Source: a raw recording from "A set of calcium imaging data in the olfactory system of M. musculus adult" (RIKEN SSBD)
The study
The authors use in vivo two-photon GCaMP imaging in adult mice to record olfactory sensory neurons, their axon terminals in olfactory bulb glomeruli, and mitral/tufted cells, comparing activity during nasal airflow and during odors at several dilutions.

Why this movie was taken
It is one trial (trial 2, field anterior3, airflow rate 200, probably mL/min) of a series that repeats several airflow rates in the same field. It shows sensory neuron axon terminals in glomeruli; the GCaMP variant is not recorded. Both panels show the same 509 x 509 µm field, 1.99 µm per pixel. Left: fluorescence (gray, fixed contrast, lightly smoothed). Right: dF/F against the mean of 0-9 s: black no change, red +12%, yellow +32%, white +60% or more, blue -10%, cyan -20%. There are 104 frames, 0.429 s apart, from 0.0 to 44.2 s. Stimulus times are not recorded; onset at about 13 s is inferred from sampled trials of the series, and the end is unknown. Frames are a 3-frame running mean, with no motion or bleaching correction. Single sniffs cannot be resolved, and fast flicker or banding may be aliasing. The trial was not chosen for its content and may be uneventful.

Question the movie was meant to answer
Does fluorescence in the glomeruli change during nasal airflow without an added odor and, if so, where and when?

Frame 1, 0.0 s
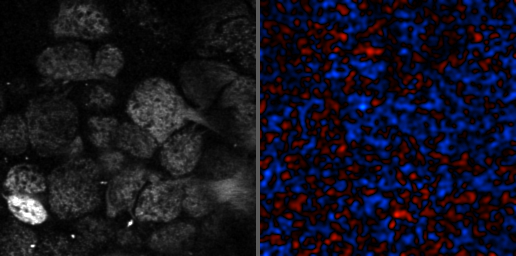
The olfactory sensory neurons (OSNs) here end in the glomeruli of the olfactory bulb, and GCaMP in their axon terminals reports presynaptic calcium. From other work, axons of neurons expressing the same odorant receptor converge on the same few glomeruli, so each rounded, finely mottled patch, roughly 60-120 µm across, is probably one receptor channel. The dark gaps between them would hold periglomerular cells and vessels, and the tapering fibrous strands joining some glomeruli look like incoming axon bundles. When spikes arrive, calcium enters the terminals and drives glutamate release onto mitral and tufted cells. Many OSNs also respond weakly to mechanical pressure through the odorant receptor cascade, so airflow alone could excite some of them; trace odorants in the air could do the same.

At this moment the terminals appear to be at rest. The dF/F is a fine patchwork of small rises and falls that outlines no glomerulus, as expected from photon noise, with faint broad banding that may be aliased. Resting brightness differs strongly, with one small glomerulus far brighter than its neighbours. That could reflect more GCaMP, denser axons or higher resting calcium, so it does not by itself mean activity. The question is which glomeruli, if any, leave this baseline when air flows.

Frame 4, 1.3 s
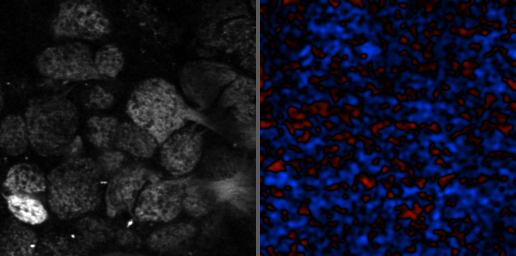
The OSN terminals stay at rest, with no glomerulus raising its calcium as a unit. Small rises and falls in dF/F keep rearranging and cross glomerular borders, and by 1.3 s some line up in horizontal streaks that pass through both glomeruli and the gaps between them. Axons sharing a receptor would more likely brighten together within one glomerulus, so this looks like noise and scan-related banding.

The one patch that keeps recurring is a weak rise of roughly 10% in the lower part of the glomerulus beside the dark, vessel-like slit. It changes shape and never fills the glomerulus. It could be spontaneous firing in a subset of terminals, but a slight tissue shift at this edge would look the same, so I would not call it a response.

The very bright small glomerulus also holds steady, which fits a stable difference in resting fluorescence rather than a brief burst of activity.

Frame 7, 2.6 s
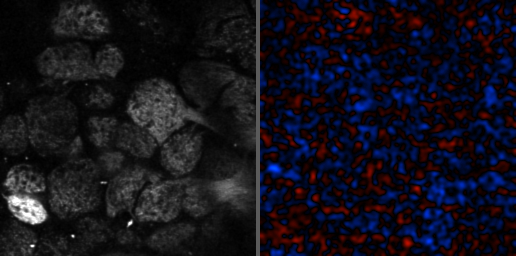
The OSN terminals remain at rest: no glomerulus raises or lowers its calcium as a unit, and resting fluorescence keeps the same pattern. The weak rise in the glomerulus beside the vessel-like slit persists to about 2.1 s, then has largely broken up by 2.6 s, leaving only a small spot higher in that glomerulus. This weakens the case for sustained firing there. Part of its persistence comes from the running mean, which carries one noisy frame into its neighbours.

By 2.6 s, scattered rises of about 10% are more common along the top and bottom of the field. They run from the uppermost glomerulus into the dim tissue beside it, and across the lower glomeruli and the gaps between them. Receptor-specific input should respect glomerular borders, so slow banding or a slight shift in tissue depth is likelier, although weak activity shared by many OSNs cannot be excluded.

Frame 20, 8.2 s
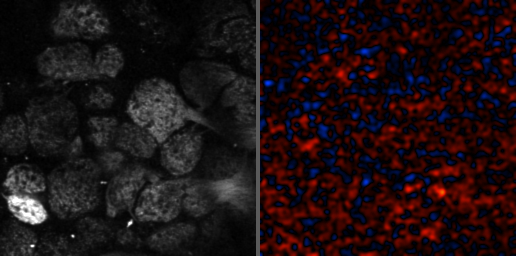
The sensory terminals now shift together rather than glomerulus by glomerulus. dF/F leans slightly negative at 3.4 s, is mixed at 4.3-5.1 s, then rises weakly over most of the field by 6.4 s. The rise is broadest near 7.3 s and is fading in the upper field by 8.2 s. Because it includes the dim gaps between glomeruli and precedes the inferred airflow onset, a small focus drift or brightness change is likelier than receptor-specific input. Weak, breathing-linked firing shared by many OSNs remains possible.

The clearest local rise follows the fibrous strand, probably an axon bundle, at 7.3 s. A spot of about 20% remains at 8.2 s where the slit-side glomerulus meets its smaller neighbour. It fills neither, so I would not call it a glomerular response. The slit-side glomerulus's lower edge, which rose earlier, dips at 4.3-5.1 s, favouring tissue movement there.

This rise lies inside the 0-9 s baseline, so later changes this small will be hard to attribute to airflow.

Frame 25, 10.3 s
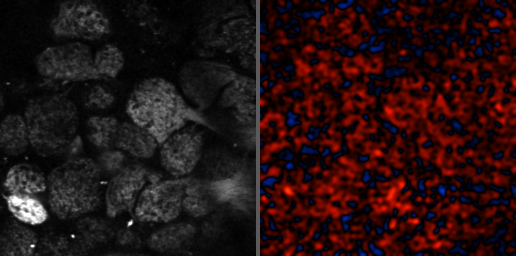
The OSN terminals now show their first changes that roughly follow glomerular outlines, before the inferred airflow onset, but the changes are small and look shared. The uppermost glomerulus averages about +5-6% at 9.0-9.9 s and is back near 3% by 10.3 s. The paired glomeruli below it reach only 3-4% from about 9.4 s, and the large glomerulus with the tapering axon bundle 4-5% by 10.3 s.

Weak firing across several receptor channels, perhaps driven by the mouse's own breathing, could raise presynaptic calcium this way. However, the rise grows smoothly with resting brightness, from about 1% in the dimmest gaps to about 5% in the brightest tissue. A shared brightness change over a constant detector background would do exactly that, so following the outlines is not evidence for calcium here. The downward order need not be spread through tissue either: line-by-line scanning can turn a rhythmic, shared signal into a slowly rolling band.

Beside the vessel-like slit, a narrow streak rises by 9.9-10.3 s while the spot that was raised at 8.2 s dips. These opposite changes favour a slight local tissue shift.

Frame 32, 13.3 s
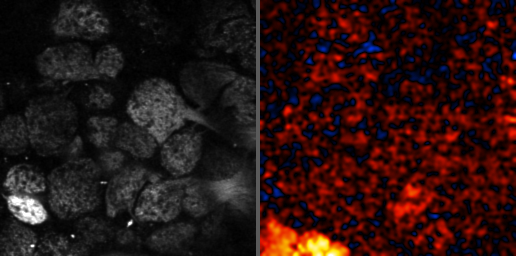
Sensory terminals in the two dim glomeruli at the field's lower-left corner now take up calcium strongly. Both are near baseline at 12.9 s, but at 13.3 s the corner glomerulus averages about +17% and its inner neighbour about +30-35%, with brighter patches inside. The very bright glomerulus just above stays flat, so a tissue shift or general brightening is unlikely. Airflow has probably made their axons fire, opening presynaptic calcium channels, but pressure and trace odorants cannot be told apart here. The timing fits the inferred onset.

The slit-side glomerulus averages only about 7%, barely above its 4-5% of the previous second, so whether it is responding is still open. Because lower lines are probably scanned later, glomeruli higher up may simply not have been caught yet; the running mean also dilutes and blurs this onset.

Before this, the uppermost glomerulus rose weakly again, to about 5%, at 12.0-12.4 s. That is about 3 s after its previous rise, as an aliased breathing rhythm might produce, but two such small rises cannot exclude brightness drift.

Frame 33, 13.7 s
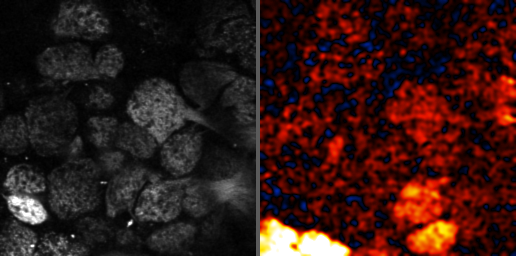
Airflow is now recruiting a selective set of receptor channels, as calcium builds in the sensory terminals of several glomeruli. Over much of the lower-left pair the display saturates, but the fluorescence panel does not, and scaled to match it puts the corner glomerulus near +60% and its inner neighbour near +95%. Low resting fluorescence may exaggerate these percentages.

The slit-side glomerulus now fills its outline at about 15%, making terminal calcium likelier than an edge shift. The glomerulus below it goes from about 4% to about 20%. It looks later than the lower-left pair at the same level mainly because its response is smaller: each reaches half of its early rise at about 13.7-13.9 s, within one frame, so there is no sign that its axons fire later.

The right-edge glomerulus and the small wedge-shaped one in the left half rise by about 10%, and the bundle-bearing one by about 7%. The very bright glomerulus and its large dim neighbour stay flat, arguing against whole-field movement. Different pressure sensitivity or trace odorants could explain this selectivity.

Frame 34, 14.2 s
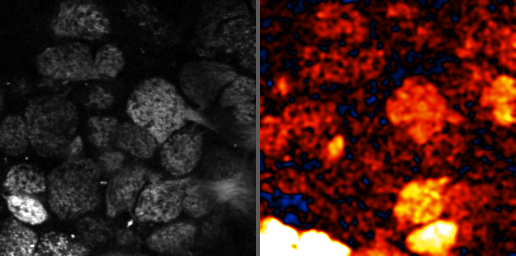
The recruited sensory axons keep loading their terminals with calcium, and the responding glomeruli now stand out as whole units. The bundle-bearing glomerulus climbs to about 14% and fills its outline, with a weaker rise reaching the start of its tapering strand. Spikes travelling in along that bundle could cause this, although out-of-focus light from the terminals could too. The slit-side glomerulus reaches about 25%, the right-edge one about 20% and the small wedge-shaped one about 25%. The glomerulus below the slit-side one reaches 40-45%, pulling well ahead of it. The lower-left pair stays saturated on the display while its raw fluorescence still climbs.

The glomerulus directly below the bundle-bearing one stays near 5%, where it was before airflow, so closely packed neighbours receive different input. The uppermost glomerulus, at about 7%, is hardly above its pre-airflow rises, so breathing or brightness drift could explain it. The left-edge pair, at about 7-10%, has moved beyond the 3% it showed before, which suggests a weak airflow response. The very bright glomerulus now dips by about 2% on average, in patches; reduced tonic firing or a small tissue shift could do this.

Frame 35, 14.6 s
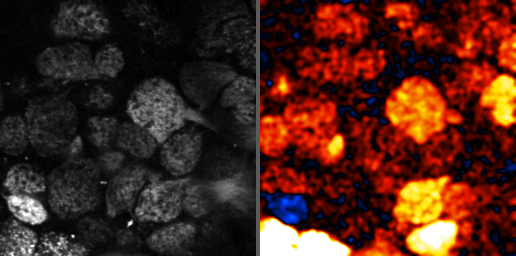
Airflow now seems to push receptor channels in opposite directions: many sensory terminals gain calcium while those of the very bright glomerulus lose it. Its dip has gone from patchy to filling the outline, at about -5%, and stops at the border with the glomerulus above, which rises by about 7%. The tissue has not yet measurably moved sideways, which favours a real drop in terminal calcium. These axons may have been firing tonically and now fire less, for example because something in the air inhibits their receptor, as odorants can do in flies (PMC5676773). Alternatively, periglomerular cells may be releasing GABA, or short axon cells GABA and dopamine (PMC7304284), both of which inhibit OSN terminals in other work.

Among activated glomeruli, the bundle-bearing one climbs to about 22%. The slit-side, right-edge and wedge-shaped glomeruli all reach about 32%, and the one below the slit-side glomerulus now saturates over nearly half its area. The two left-edge glomeruli reach about 12-16%, several times their pre-airflow fluctuations, so breathing alone explains them poorly.

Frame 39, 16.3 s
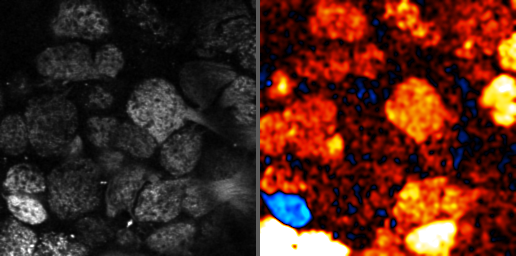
The responding receptor channels now diverge in time, so sensory input is being reshaped while the airflow probably continues. Terminals of the slit-side glomerulus pass their peak, easing from about 32% at 14.6 s to 22%, while its smaller neighbour climbs to about 23%. The wedge-shaped glomerulus slips from about 34% to 27%, but the right-edge one keeps loading calcium, to about 40-45%. Behind its display saturation the lower-left pair has also peaked, at roughly +180% and +155% near 15 s in the scaled fluorescence, and begins to ease. Declines in only some channels suggest adaptation of transduction in the cilia or presynaptic inhibition, rather than the stimulus ending.

The very bright glomerulus keeps losing calcium, step by step, to about -15%, with sharp borders. Such a slow slide fits calcium clearing after tonic firing falls, or lasting GABA or dopamine inhibition. Inhibition driven from the saturated glomeruli below is less likely through GABA-B receptors, whose effect on OSN terminals is largely confined within a glomerulus in other work (PMC7335155).

The uppermost and left-edge glomeruli stay raised at about 12-15%, well above their small pre-airflow rises, which favours weak airflow responses. The tissue also begins to slide sideways, but by only about 0.5 µm, far too little to dim a whole glomerulus.

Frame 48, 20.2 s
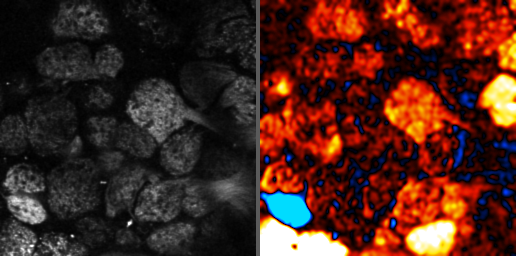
Airflow-evoked input is weakening in most receptor channels, at different rates, so the airflow probably continues while the terminals or their axons adapt. The slit-side glomerulus falls from about 22% to 14%, mostly by 18 s, while its smaller neighbour holds near 25%. The large left-edge glomerulus fades from about 12% to 7% and the larger of the upper pair from 9% to 6%; the bundle-bearing one eases only slightly, to about 18%. The right-edge glomerulus stays near 42%, and the one below the slit-side glomerulus holds. The lower-left pair still saturates the display, but its scaled fluorescence slides from about +165% to +130% and from +150% to +125%, so even the strongest channels decline. Such uneven decay fits adaptation in the cilia or presynaptic inhibition.

The very bright glomerulus reaches the display's -20% floor by about 18-19 s, and its raw fluorescence keeps falling, to about -26%. Its fine mottling stays equally sharp while it dims, so the focus has hardly changed and sustained suppression of its axons fits best. The tissue has slid sideways by about 0.8 µm, which explains the rim on its upper neighbour and the thin negative edges elsewhere.

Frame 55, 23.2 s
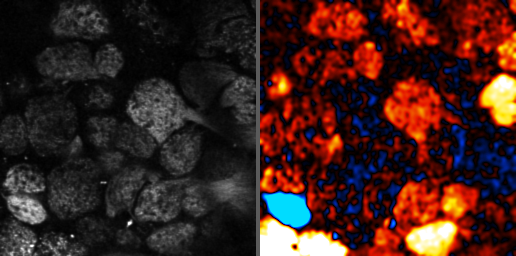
Most responding channels keep some calcium in their terminals, so airflow-evoked input probably continues, but the strongest ones are still declining slowly. The lower-left pair saturates the display while its scaled fluorescence slides from about +125-130% to +100%. The right-edge glomerulus holds near 45%, and the slit-side glomerulus's smaller neighbour stays near 25%. The very bright glomerulus sits at the display floor, yet its raw fluorescence still falls, from about -26% to -30%, so its suppression is deepening rather than adapting.

The bundle-bearing, slit-side and left-edge glomeruli hold or strengthen by no more than about 2% at 20.6-21.5 s, then sag. By 23.2 s the bundle-bearing one is down to about 13% and the large left-edge one to 5%. The right-edge gaps turn slightly negative too, so drift or an aliased breathing rhythm may contribute. A rebound that small hardly counts against adaptation.

The smaller of the upper pair fills its outline more clearly by 22.3 s, at about 15%, while its larger partner stays near 5%. That contrast between neighbours favours separate receptor input.

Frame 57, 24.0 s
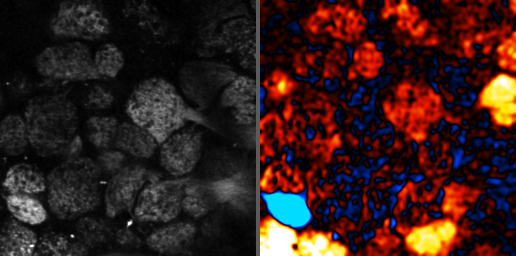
Calcium now drops abruptly in nearly all activated sensory terminals, much faster than the slow decline before it, suggesting that airflow-evoked input has just stopped. The inner glomerulus of the lower-left pair leaves display saturation by 24.0 s, its scaled fluorescence halving from about +100% to +54%. Its corner partner still saturates over most of its area but falls from about +100% to +77%. The glomerulus below the slit-side one falls from about 49% to 35%. The slit-side glomerulus drops to about 4%, and its smaller neighbour, steady until now, to about 16%. The gaps nearby do not become clearly more negative, so shared drift alone is an unlikely cause.

The loss gathers speed between 23.2 and 24.0 s and is largest low in the field, where the rise also appeared first. It comes roughly 10 s after the inferred onset. If airflow has ended, axons would stop firing and their terminals would clear calcium, with later-scanned lines showing it first. A breathing-linked dip remains possible, because the right-edge glomerulus falls only slightly. The very bright glomerulus stays at its lowest, about -32% in raw fluorescence.

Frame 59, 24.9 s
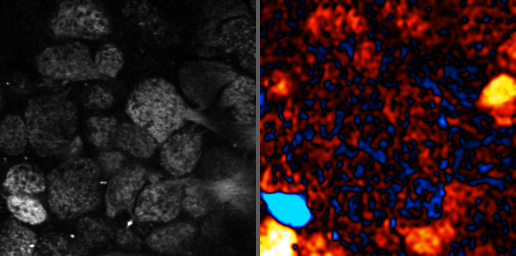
Sensory terminals across the field are now clearing calcium together, so airflow-evoked input has most likely ended, at about 23.6-24.0 s. The lower-left inner glomerulus falls to about 13%, and its corner partner leaves saturation over most of its area. The glomerulus below the slit-side one drops to about 15%. The bundle-bearing glomerulus thins at 24.5 s and loses its outline by 24.9 s. The gaps do not darken to match, making drift unlikely, and the breadth and persistence of the fall weaken a breathing dip or adaptation as causes.

The very bright glomerulus turns at the same moment: although the display stays at its floor, its raw fluorescence rises from about -32% at 24.0 s to -26%. Release from suppression as the others lose their drive ties both to the same stimulus and makes unrelated drift or bleaching an unlikely cause.

Clearance is uneven. The right-edge response splits: its upper lobe stays near 30-35% while the lower one falls to about 12%, so these may be two glomeruli with different input or calcium clearance. The slit-side glomerulus is back at or just below baseline.

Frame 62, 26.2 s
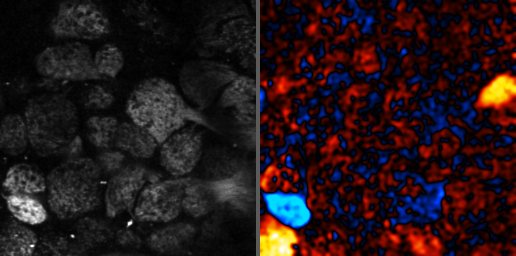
Sensory terminals keep clearing calcium while the very bright glomerulus keeps recovering, both consistent with airflow having ended. The lower-left inner glomerulus and the one below the slit-side glomerulus are down to about 6%. The corner glomerulus leaves saturation, at about 40%, much more slowly than its inner neighbour. Terminals with the same indicator should clear calcium at similar rates, so some corner axons are probably still firing. The right-edge upper lobe barely falls, to about 30%, while its lower lobe nearly empties, supporting two separate glomeruli, one with lingering firing or slower clearance.

The very bright glomerulus lifts off the display floor from its centre by 25.3-26.2 s, and its raw fluorescence goes from about -26% to -19%. Returning tonic firing or fading presynaptic inhibition would do this; bleaching alone would not reverse.

The slit-side glomerulus averages 2-3% below baseline, with deeper patches in its lower part and beside its smaller neighbour, which stays slightly positive. That sharp border suggests weak post-response suppression of its terminals, but so small a dip could also come from the remaining tissue shift.

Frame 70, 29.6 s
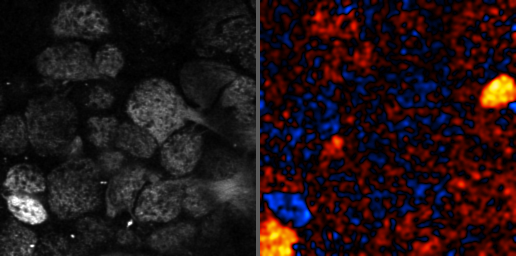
Axons of the very bright glomerulus are escaping suppression: its dF/F recovers steadily from about -18% to about -6%, keeping its sharp outline and mottling. This gradual reversal supports returning tonic firing or waning GABA or dopamine inhibition, and argues against a lasting focus change. The slit-side dip also returns to baseline by about 28-29 s, as brief post-response suppression would, though tissue shift remains possible there.

Input persists unevenly. The corner glomerulus falls slowly, from about 38% to 23%, while the right-edge upper lobe holds near 28-30% some 5 s after the likely end of airflow. Neighbouring terminals cleared within about 2 s, so lingering firing, perhaps to a retained trace odorant, is likelier than slow calcium clearance. A small negative patch lies beside this lobe from 29.2 s, but the sideways shift is shrinking, to about 0.4 µm, and would not raise the lobe's interior.

The small wedge-shaped glomerulus strengthens again, from about 5% to 10%, while its large left-edge neighbour dips by about 2%, in patches. Late firing could explain the rise; movement along their shared border would explain the pairing.

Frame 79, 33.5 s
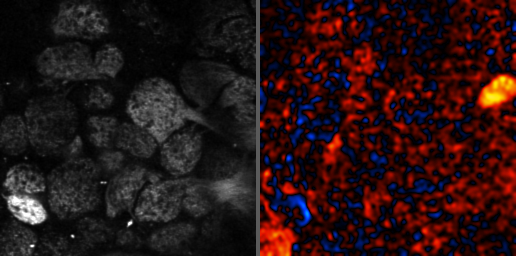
Axons of the very bright glomerulus have largely regained their resting calcium: the interior returns close to baseline by 31.8 s, which fits restored tonic firing or the end of presynaptic inhibition. What remains is a crescent of about -15% along one side. The bundle-bearing glomerulus dips on the same side at 31.8 s while its opposite rim rises, and the very bright glomerulus's upper neighbour also brightens at its far edge. Such matching edge pairs fit the roughly 0.4-0.5 µm of sideways tissue shift that has remained since the airflow. That shift leaves the interior unchanged, so the crescent says little about axons but does not undermine the earlier loss across the whole glomerulus.

Residual input keeps fading in the corner glomerulus, from about 22% to 14%. The right-edge upper lobe slips from about 30-33% to 25%, some 9-10 s after airflow probably ended, which favours lingering firing that is slowly waning. The wedge-shaped glomerulus stays near 10-14% even as its large neighbour's dip waxes and wanes, so movement along their shared border explains it less well.

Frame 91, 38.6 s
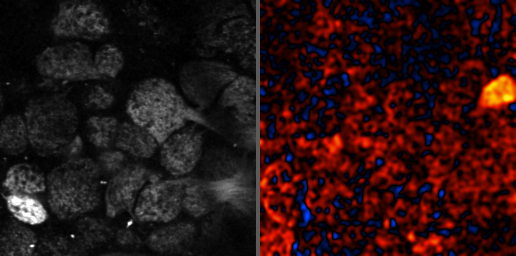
Most sensory terminals now sit near resting calcium, and only a few channels stay raised, about 15 s after airflow probably ended. The corner glomerulus keeps clearing, from about 13% to 9%, as residual firing fading away would. The right-edge upper lobe wavers between about 25% and 30% without a clear trend, with a sharp outline. Sustained firing in its axons could do this; the sideways shift is small and steady and would not raise its interior, though a local focus change cannot be excluded.

The very bright glomerulus's interior stays near baseline, so its axons have probably recovered. Its negative crescent persists, thinning by 38.6 s, and its opposite rim stays slightly raised. This matches the steady residual displacement of about 0.4 µm rather than continuing suppression.

The wedge-shaped glomerulus holds near 12-14% as its large neighbour's dip fades, favouring its own weak input. The glomerulus below the slit-side one drifts from about 4% to 7% by 37-38 s; weak renewed firing could explain that, but so small a rise lies close to the shared fluctuations.

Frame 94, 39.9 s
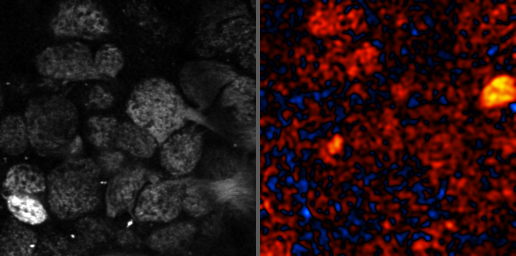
The sensory terminals of the uppermost glomerulus and the smaller of the pair below gain calcium only weakly, if at all, without visibly responding a second time to airflow. The uppermost goes from about 4% to 6% and the smaller one from about 2% to 8% by 39.9 s, while the diffuse rises lower in the field thin out. Rises of similar size in the upper glomeruli appeared before airflow, so a shared, breathing-linked signal seen as an aliased rolling band, or brightness drift, is the likeliest cause.

The wedge-shaped glomerulus holds near 14-15% and stands out more clearly as the tissue around it slips toward or below baseline. That supports its own weak, lingering input over a shared brightness change. The right-edge upper lobe also stays raised, near 25%, with a small negative patch beside it from 39.1 s; the tissue remains displaced by about 0.4 µm, which can mark such edges but not lift the interior.

The very bright glomerulus's negative crescent shrinks to a spot while its interior stays near baseline, leaving no sign of continuing suppression of its axons.

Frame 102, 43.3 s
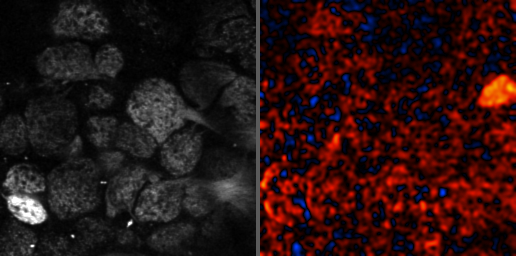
The last raised channels now ease slightly, and no new response appears. The wedge-shaped glomerulus falls from about 15% to 9-12%, mostly between 39.9 and 42.9 s, and the right-edge upper lobe eases from about 25% to 20%. Both fit residual firing that is slowly waning, although a small focus change could contribute. The corner glomerulus, at about 4%, no longer stands out from its surroundings, so its terminals have probably cleared.

The weak rises in the upper glomeruli fade to about 3-4% by 41.2-42.1 s while a diffuse rise, averaging about 4%, spreads low in the field by 43.3 s, across glomeruli and gaps alike. This top-to-bottom order suits a shared breathing-linked signal or brightness drift, not receptor-specific input.

The very bright glomerulus's negative edge becomes clearer from 41.2 s while its opposite rim brightens. The tissue has not moved again: its small displacement since the airflow is unchanged. The rim brightens instead as the whole glomerulus rises a few percent with the field, so the edge pair says little about its axons.

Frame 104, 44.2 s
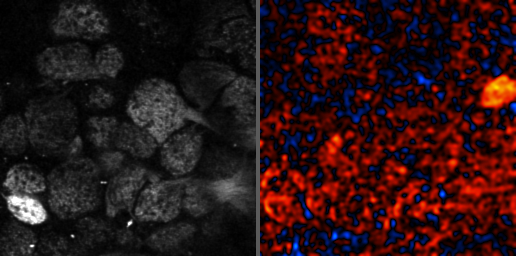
The sensory terminals end the trial without a new response. The right-edge upper lobe holds near 20% and the wedge-shaped glomerulus near 12%, so neither keeps falling in the final second, though both stand well below their level during the airflow. Lingering axon firing could sustain both. A negative spot at the lobe's lower edge by 44.2 s marks the small residual tissue displacement, which would not raise the lobe's interior.

Diffuse rises averaging about 5% persist low in the field and along the fibrous strand, while the bottom strip stays lower, with patches below baseline. These bands cross glomeruli and gaps, so drift or an aliased breathing rhythm is likelier than receptor-specific input.

Overall, fluorescence did change during the probable airflow: selected glomeruli rose from about 13 s, strongest in the lower-left pair, and mostly fell after about 23.6 s. The very bright one showed suppression that reversed as the others cleared. Pressure and trace odorants remain inseparable as causes.

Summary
Olfactory sensory axons sharing a receptor converge on the same glomeruli, where GCaMP reports presynaptic calcium, the trigger for glutamate release. Before about 13 s the terminals showed only shared fluctuations of a few percent, possibly breathing-linked or brightness drift. At 13.3 s the two dim lower-left glomeruli rose sharply, saturating the display by 13.7-14.2 s; the fluorescence panel puts their peaks near +180% and +155% at about 15 s. The glomerulus below the slit-side one (over 50%) and the slit-side, right-edge, wedge-shaped and bundle-bearing glomeruli rose nearly together with them, while some close neighbours stayed near baseline. The very bright glomerulus instead lost signal, passing the -20% display floor by about 18-19 s and reaching about -32%. Most responses eased at different rates while airflow probably continued, including the lower-left pair, which lost about a third of its peak by 22.3 s. From 23.6-24.0 s most activated terminals cleared calcium, and the very bright glomerulus began to recover in the same second, reaching baseline by about 32 s. The corner glomerulus faded over more than 10 s, and the right-edge upper lobe was still about 20% up at 44.2 s.

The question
Yes: fluorescence changed in selected glomeruli during the probable airflow. Rises began at 13.3 s, were strongest in the lower-left pair and the glomerulus below the slit-side one, and mostly fell after 23.6-24.0 s. The very bright glomerulus fell and recovered, as the 14.2, 23.2 and 29.6 s frames show even in raw fluorescence. The 13.3, 13.7, 20.2 and 24.9 s frames show where and when.

The movie answers the question only partly. Strong changes follow glomerular borders and exceed a sideways tissue shift of at most about 0.8 µm, but stimulus times are inferred, the dF/F display saturates, and shared drift hides changes below about 5%. Four other trials of the same field, at rates 50, 200 and 300, show strong rises at the same time in the lower-left pair and the same suppressed glomerulus, so the map is reliable. None separates pressure from trace odorants or altered breathing.

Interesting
1. The very bright glomerulus was suppressed during airflow and recovered once the others cleared; the same happened in all four other trials. Its fine mottling stayed sharp as it dimmed, so movement or focus is an unlikely cause. Its axons may fire tonically and then fire less, perhaps because something in the air inhibits their receptor, or receive GABA or dopamine inhibition. GABA-B inhibition of these terminals is largely intraglomerular in other work (PMC7335155), whereas dopamine and GABA come from short axon cells that reach many glomeruli (PMC7304284). I am confident of the signal loss, not of its cause. Block GABA-B and D2 receptors, and image the cell bodies of the same neurons.

2. The right-edge upper lobe stayed at about 20-30% up to 20 s after airflow probably ended, while the lower lobe cleared. The other trials show the same split, including one at rate 50 with little tissue movement, so two receptor channels, one with lingering firing, is likely. Confidence is moderate. Repeat with longer recordings and purified air.

3. Channels differed in time course: the slit-side glomerulus eased from about 15 s while its smaller neighbour rose. At rate 50 the slit-side glomerulus rose only briefly and then fell below baseline, so excitation and suppression probably compete in one channel. Adaptation in the cilia or channel-specific presynaptic inhibition could contribute. Confidence is moderate. Vary flow rate and duration with recorded respiration, and compare with and without presynaptic receptor blockers.

